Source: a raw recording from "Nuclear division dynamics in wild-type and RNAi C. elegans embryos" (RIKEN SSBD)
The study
A collection of 3D time-lapse DIC recordings of early C. elegans embryos, either wild type (N2) or with one gene silenced by RNAi, made to measure nuclear division dynamics.

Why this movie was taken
It is one recording of many, not chosen for what it shows, so it may be uneventful. It films one embryo after RNAi of pat-4 (C29F9.7); the record lists another pat-4 RNAi embryo and several wild-type ones. Imaging is label-free DIC in grey, so no marker reports any molecule, and how well the gene was silenced is not stated. The six panels are six focal planes of the same embryo, 3.5 µm apart, in reading order; a nucleus can pass from one panel to the next. Scale 0.158 µm per pixel. There are 176 frames, 40 s apart, from 0 to 116.7 min; time zero is the start of recording, and time since fertilisation is not recorded. Anterior is not marked. Each frame was shrunk and divided by its median brightness, so overall brightness changes between frames cannot be read. In this copy 107 frames are missing and black, leaving about 69 usable; events in the gaps cannot be seen.

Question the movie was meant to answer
When and where do nuclei divide in this pat-4 RNAi embryo, and does this differ from wild type?

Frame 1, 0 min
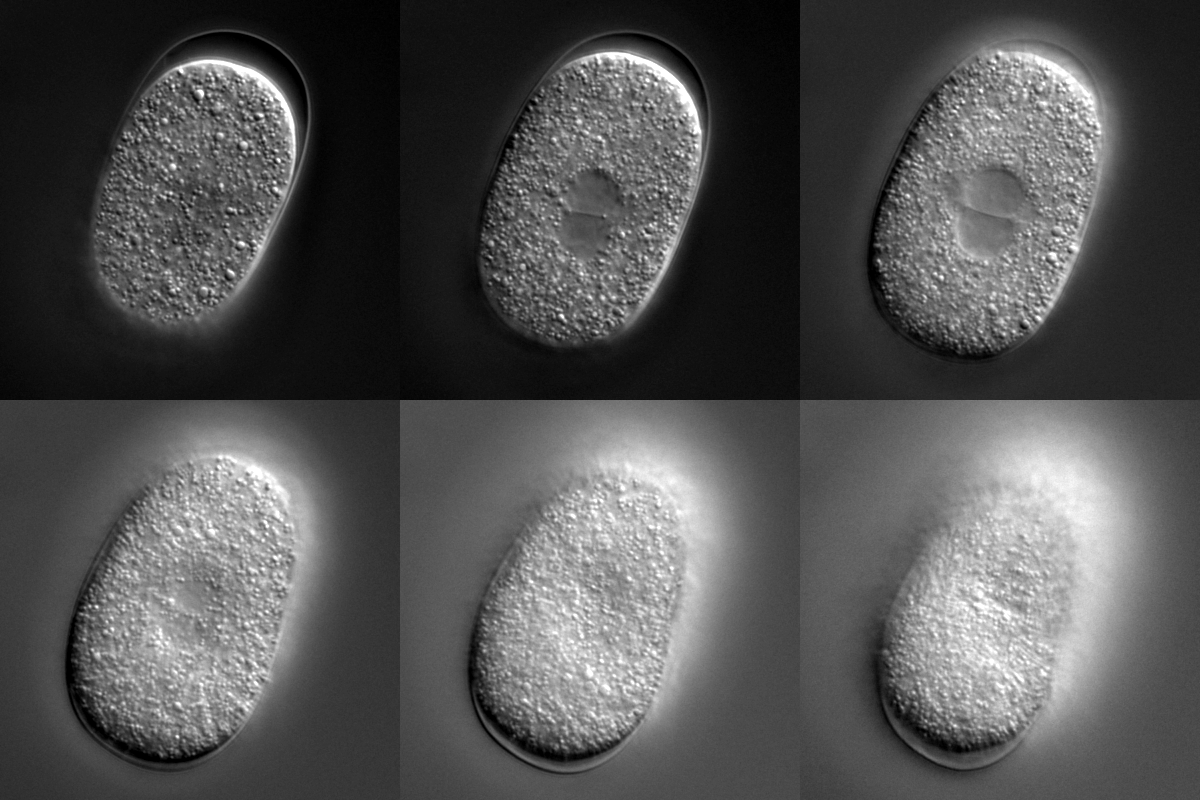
This is a one-cell C. elegans embryo inside its eggshell, with a cytoplasm packed with yolk granules. DIC shows nuclei as smooth discs because they exclude those granules. In normal embryos, the maternal pronucleus migrates to the paternal one in the posterior half. Microtubules from the sperm-derived centrosomes, pulled by dynein, then carry the pair to the centre and turn it so that the spindle forms along the long axis. PAR polarity shifts that spindle posteriorly, giving a larger AB and a smaller P1, which divide on different schedules.

The experiment asks whether silencing pat-4 changes when and where nuclei divide. PAT-4 is the worm integrin-linked kinase, known for anchoring muscle attachments later in embryogenesis, so early divisions may well be normal; knockdown here is unverified.

The embryo is now in late prophase or close to it: two large pronuclei are pressed together near the cell's middle, still separated by a sharp boundary, so their envelopes appear largely intact. That boundary runs roughly across the long axis. Because centrosomes normally sit at its two ends, the complex probably still has to rotate; a granule-poor patch at one end may mark a centrosome. No furrow is present, and anterior cannot yet be assigned.

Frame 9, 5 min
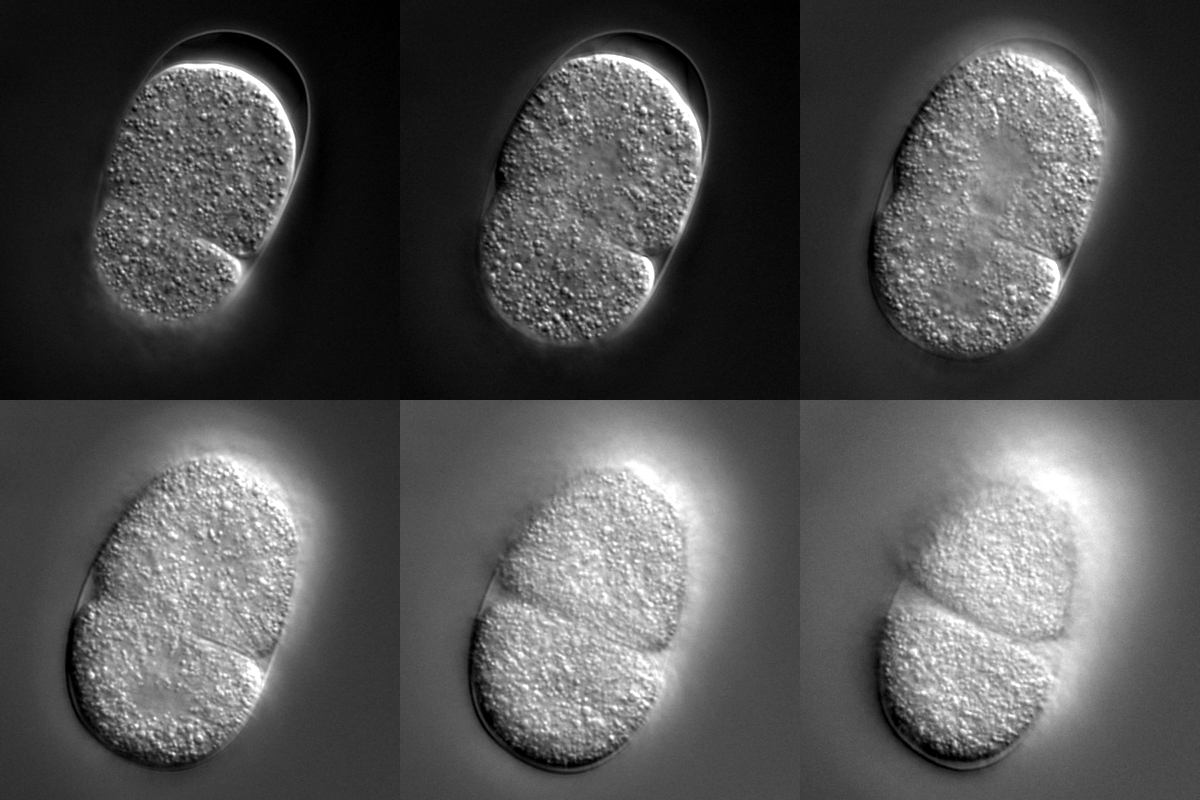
The zygote passes through its first mitosis and is now in cytokinesis. By 2 min the boundary between the pronuclei had turned to lie nearly along the long axis, supporting the predicted rotation; dynein pulling on astral microtubules is the likely motor. The pronuclear area had also become smaller and less crisp, as expected close to envelope breakdown. At 4 min that area has gone, and granule-poor zones, probably the asters with the spindle between them, stretch along the long axis before any furrow cuts the cell. The envelopes therefore broke down between 2 and 4 min, and the cell is probably in anaphase.

Now each half holds a granule-poor area, probably an aster that excludes yolk, with the separated chromosomes near its inner edge. A furrow, normally driven by RhoA-activated actomyosin, crosses the long axis. It cuts much deeper from one side, while the central planes remain joined; one-sided ingression is also normal in wild type.

The larger cell is probably AB and the smaller P1, which puts anterior at the end with the wide eggshell gap. This suggests intact polarity, and nothing so far points to a pat-4 defect.

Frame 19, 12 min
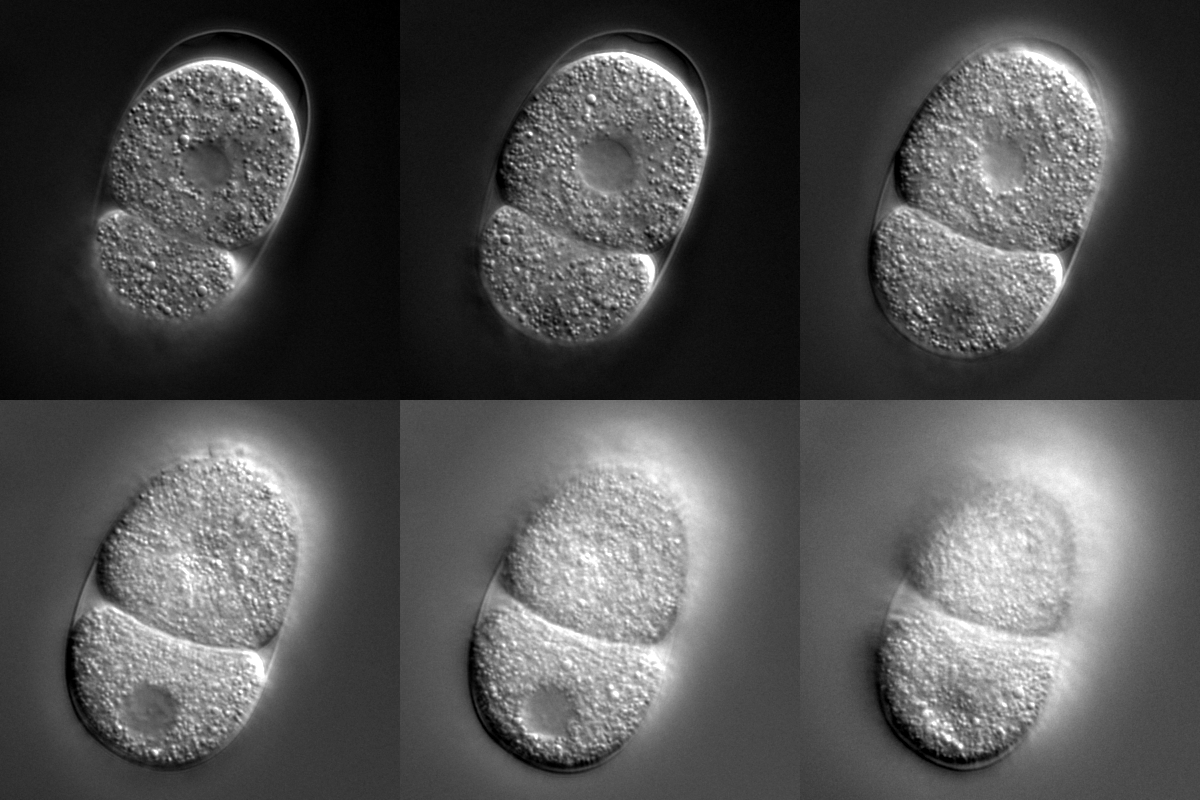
Cytokinesis finishes and both daughters enter interphase. By about 7 min a boundary separates AB from P1 in every plane, and small nuclei have re-formed close to it, on the inner side of each granule-poor aster. This supports the earlier reading of where the chromosomes lay. In P1 the aster is a band lying across the long axis; the posterior aster flattens this way in wild type too.

By 10 min both nuclei are larger and have left the boundary, AB's toward the cell centre and P1's toward the posterior. Dynein probably reels them toward their centrosomes while nuclear import and chromatin decondensation swell them. By 12 min AB's nucleus is central and the larger of the two. P1's sits deeper in the stack, so the AB–P1 axis is probably tilted.

AB now bulges into P1, perhaps because its cortical tension or pressure is higher. Both envelopes look intact and neither cell has divided again, so any AB–P1 timing difference remains to be seen.

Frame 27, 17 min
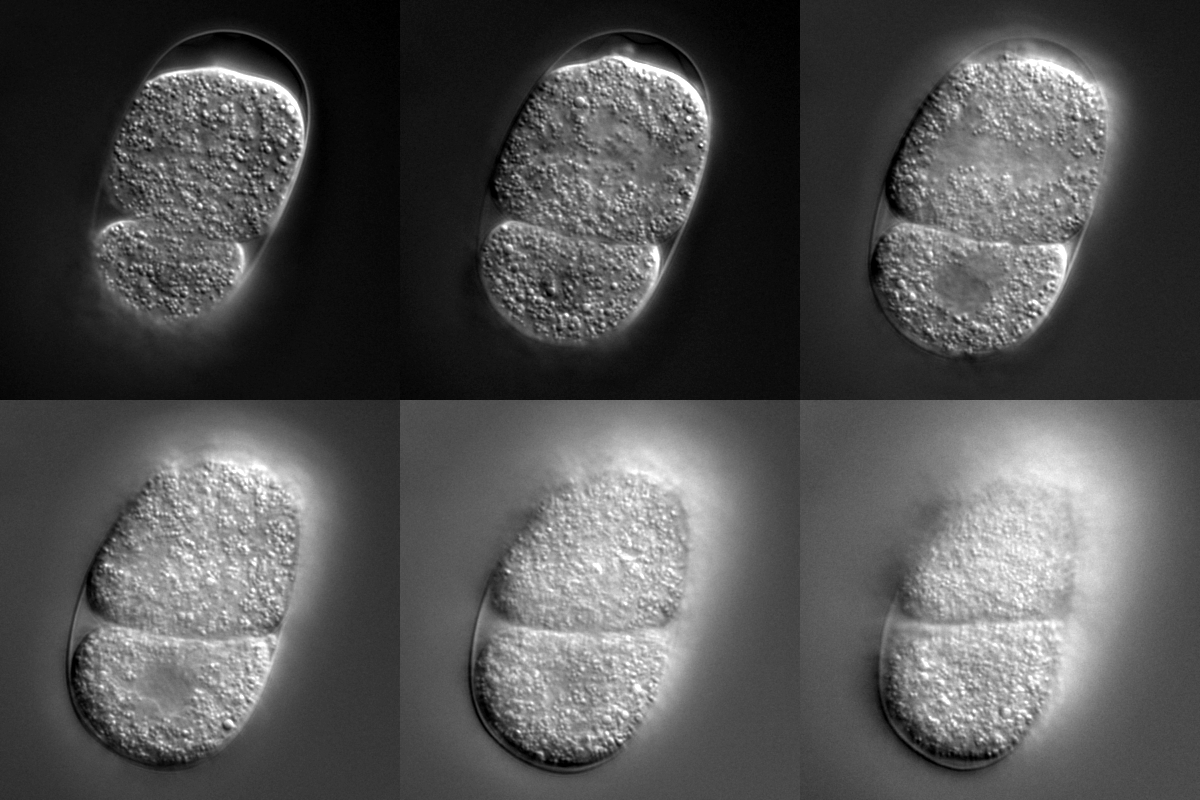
AB enters mitosis before P1, the normal order. At 14 min its nucleus was still intact and larger, with granule-poor patches, probably centrosomal asters, on opposite sides at different depths. By 17 min the disc is gone, so AB's envelope has broken down in the gap. A granule-poor band across the cell, shifting sideways between planes, is probably the spindle, transverse and tilted in depth. No furrow shows yet, so metaphase or early anaphase fits.

P1's nucleus has moved toward its cell's centre and higher in the stack. It is less crisp at 17 min, so P1 is probably in prophase, with its centrosomes perhaps still rotating. In wild type, PAR polarity advances AB's cell-cycle entry, partly through more PLK-1 and CDC-25 there and weaker checkpoint delay, so this lag suggests polarity works here.

AB broadens and the bulge into P1 flattens, probably as mitosis changes cortical tension. A small bump at AB's outer tip may be a polar body, supporting that end as anterior.

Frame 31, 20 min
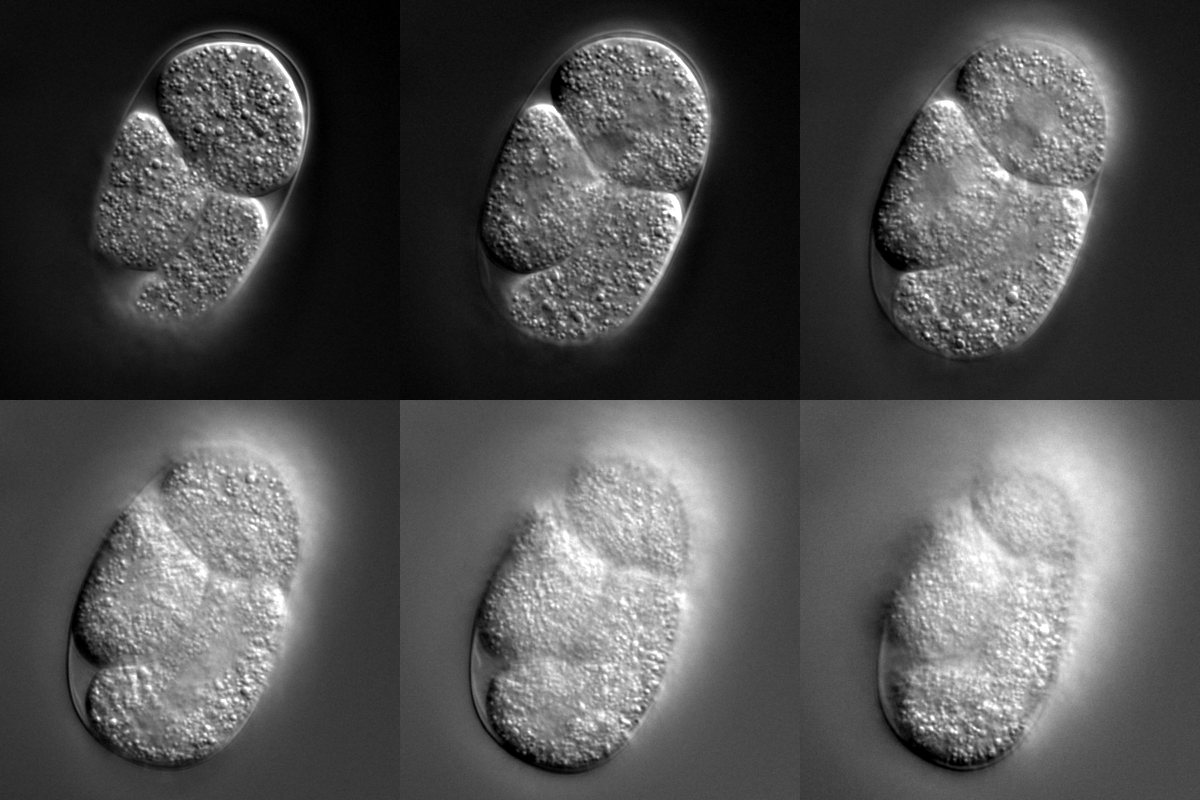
AB has divided and its daughters have slid past each other, turning the transverse arrangement into an oblique one. A furrow now separates them in every plane. One daughter fills the former gap at the anterior end and is probably ABa; the other, pushed back along P1's flank, is probably ABp. In wild type the AB spindle skews as it elongates within the tight eggshell, helped by chiral actomyosin flows, and ABp's side becomes dorsal. Granule-poor areas on both sides of the new boundary are probably asters with nuclei re-forming nearby, so AB's daughters look to be in telophase.

P1 has entered mitosis: its nuclear disc is gone, and a granule-poor streak runs obliquely along the stretched cell. That is probably its spindle, in metaphase or anaphase, along P1's long axis as expected after centrosome rotation. P1 has reached forward beside ABp to touch ABa but has no clear furrow, so it still lags AB, as in wild type.

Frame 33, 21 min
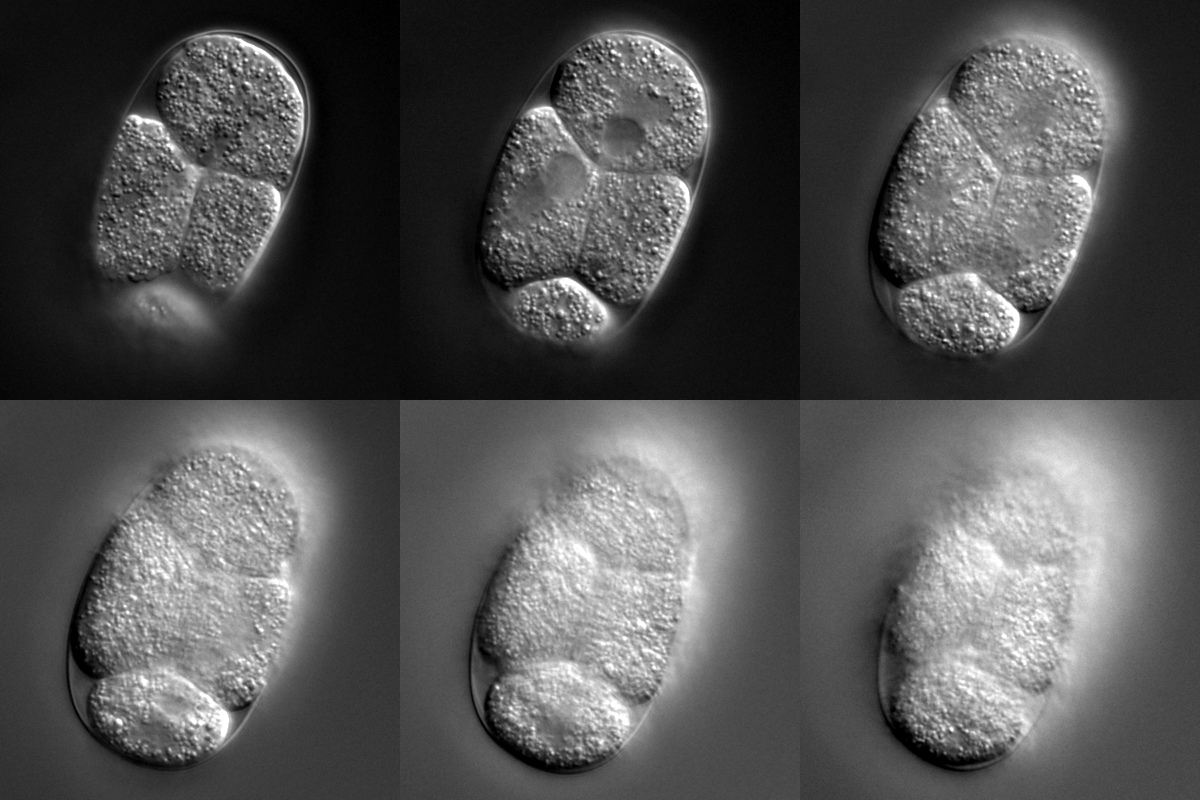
P1 divides, bringing the embryo to the four-cell stage. Within about a minute, a furrow separates a smaller cell at the posterior tip, P2, from a larger one, EMS, which lies beside ABp and touches ABa. The boundary crosses the planes where it can be followed, though a midbody link could remain. The unequal sizes and P2's place at the tip support the anterior assignment and suggest that P1 was still polarised.

ABa and ABp are ahead: round nuclei have now re-formed on either side of their shared boundary, confirming telophase, and yolk granules line up in rays around ABp's aster, probably along astral microtubules. EMS and P2 show only granule-poor areas, without crisp nuclei, so the AB–P1 lag has carried over.

P2 appears to touch both ABp and EMS. In wild type, these contacts allow Notch signalling to ABp and Wnt signalling to EMS, neither visible here. The arrangement looks normal, with no pat-4 defect evident.

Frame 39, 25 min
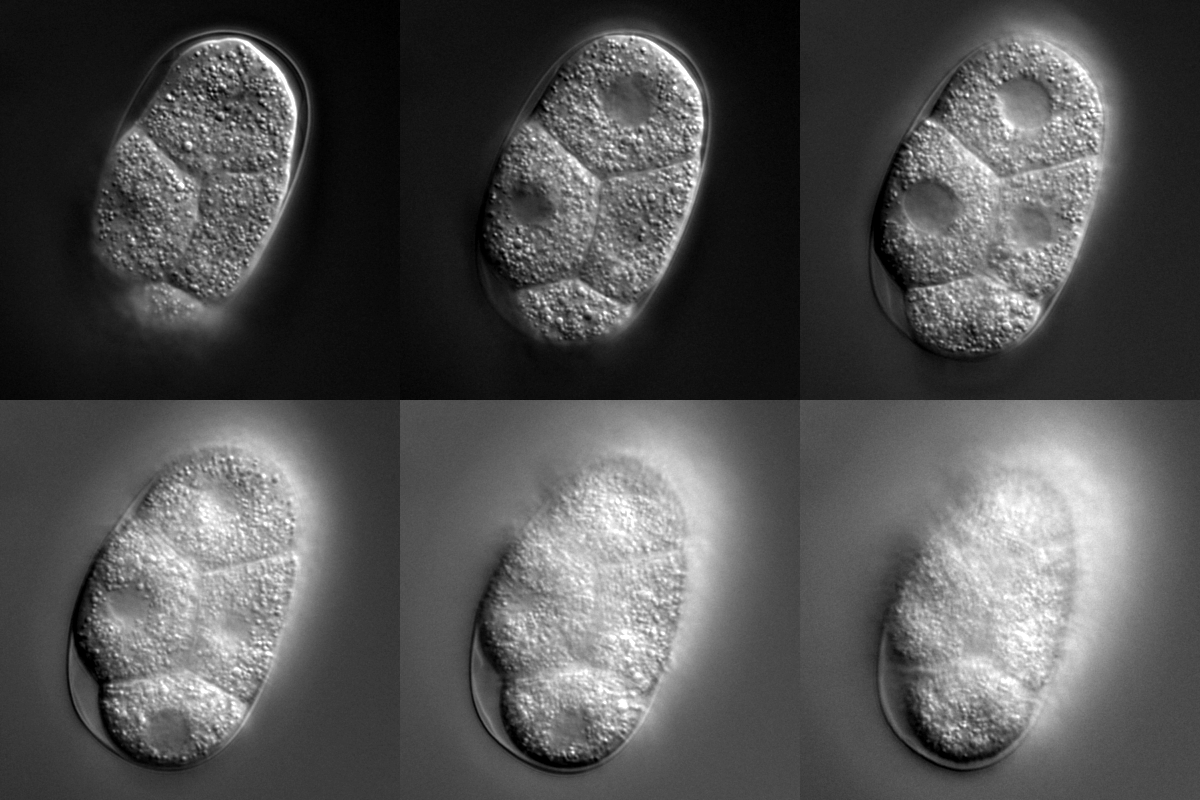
All four cells are now in interphase, with round, intact nuclei that exclude yolk. ABa's and ABp's nuclei, beside their shared boundary at 21 min, move inward and swell. ABa's is well clear of the boundary by 23 min, and ABp's reaches its cell's middle by 25 min; dynein-based centring and nuclear import are the likely causes. Both are now larger than the nuclei in EMS and P2, as expected from their head start and larger cells. A small P2 nucleus is already discernible at 23 min, while EMS's becomes clear only by 25 min. The P1 daughters have thus completed telophase.

The cells also press together: the notches between ABa, ABp and EMS largely disappear, and ABp bulges into EMS. Mitotic cortical tension probably relaxes, letting cadherin-supported adhesion widen the contacts. P2 still touches both EMS and ABp, as Wnt and Notch signalling would need. ABa and ABp remain matched, with no visible pat-4 defect.

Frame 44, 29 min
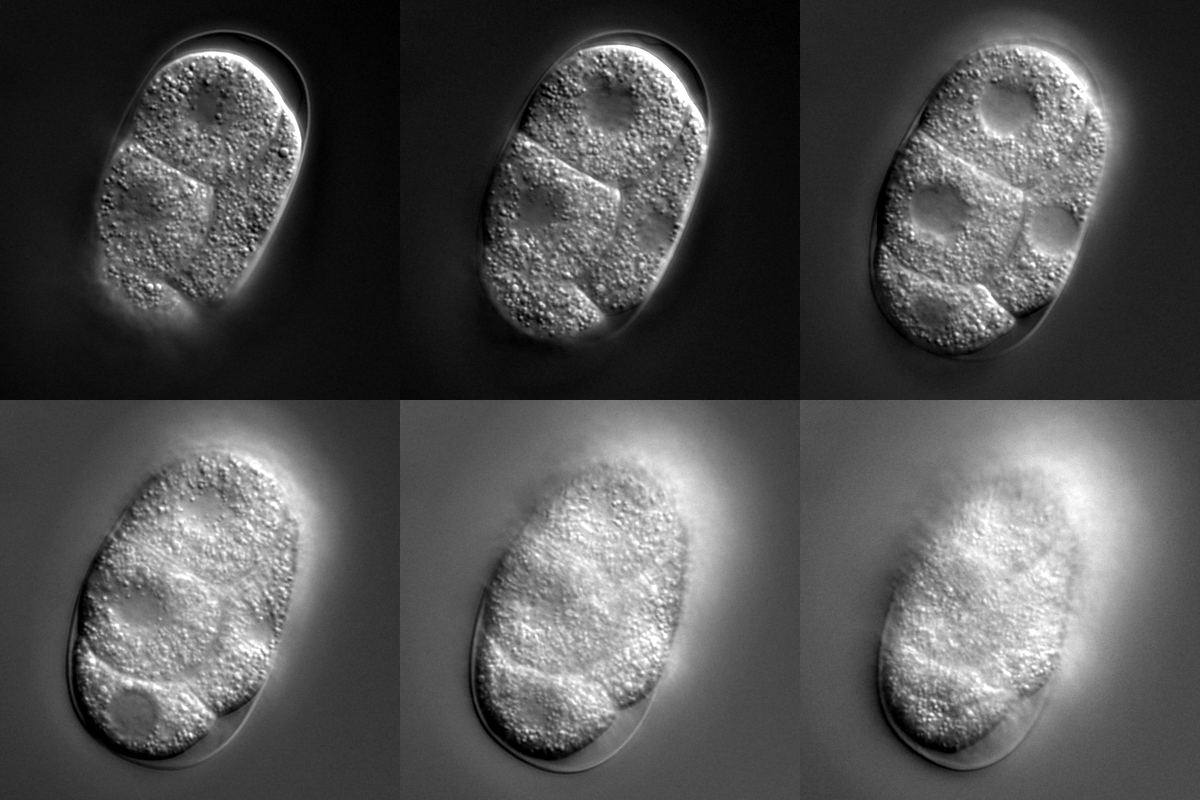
The four cells stay in interphase or early prophase while they rearrange inside the eggshell. All four nuclei are still intact at 29 min, so neither ABa nor ABp has yet entered prometaphase, about ten minutes after AB divided.

Most of the rearrangement falls after 26 min. ABp presses further into EMS, which becomes a thinner cell wrapping around it and reaching forward along ABa's flank, so the ABa–EMS boundary turns oblique. P2 slides toward ABp's side, opening a gap behind EMS and closing the one beside ABp. Its contact with ABp lengthens while that with EMS shortens in the middle planes, but both persist. ABa draws back from the anterior shell. Cortical tension and adhesion, under eggshell confinement, probably drive this; some rolling of the whole embryo could contribute.

EMS's nucleus swells and now lies against the outer, presumably ventral, cortex. ABp may have displaced it, though dynein-driven centrosome positioning is also possible. Spindle orientation cannot yet be judged.

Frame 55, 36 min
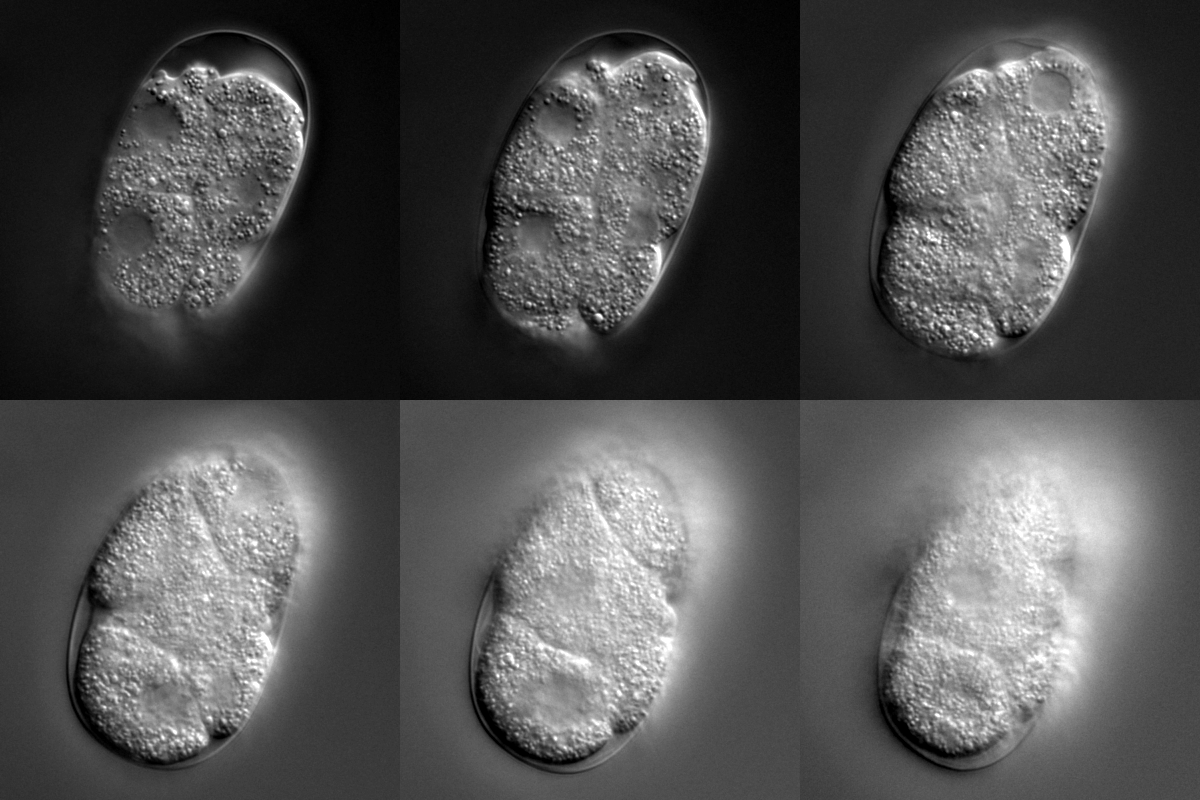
ABa and ABp divide between 30 and 36 min, still ahead of P1's daughters. At 30 min their nuclei had shrunk and blurred together, as in late prophase, while EMS's and P2's remained crisp. Spindle assembly and cytokinesis fall in the gap. By 36 min two round nuclei lie in the upper planes along the dorsal side, one sits anteriorly at mid-depth and another lies deep, so each AB cell has probably split along depth, the presumed left–right axis. The deeper daughters lie further anterior, resembling the wild-type skew driven by chiral cortical flow, though handedness depends on the unstated depth direction.

EMS has probably also divided: a ventral notch separates two granule-poor nuclear areas, likely MS anteriorly and E against P2. P2 is rounder but still undivided; its broad, indistinct central clearing suggests it is entering mitosis. This approximately seven-cell order matches wild type.

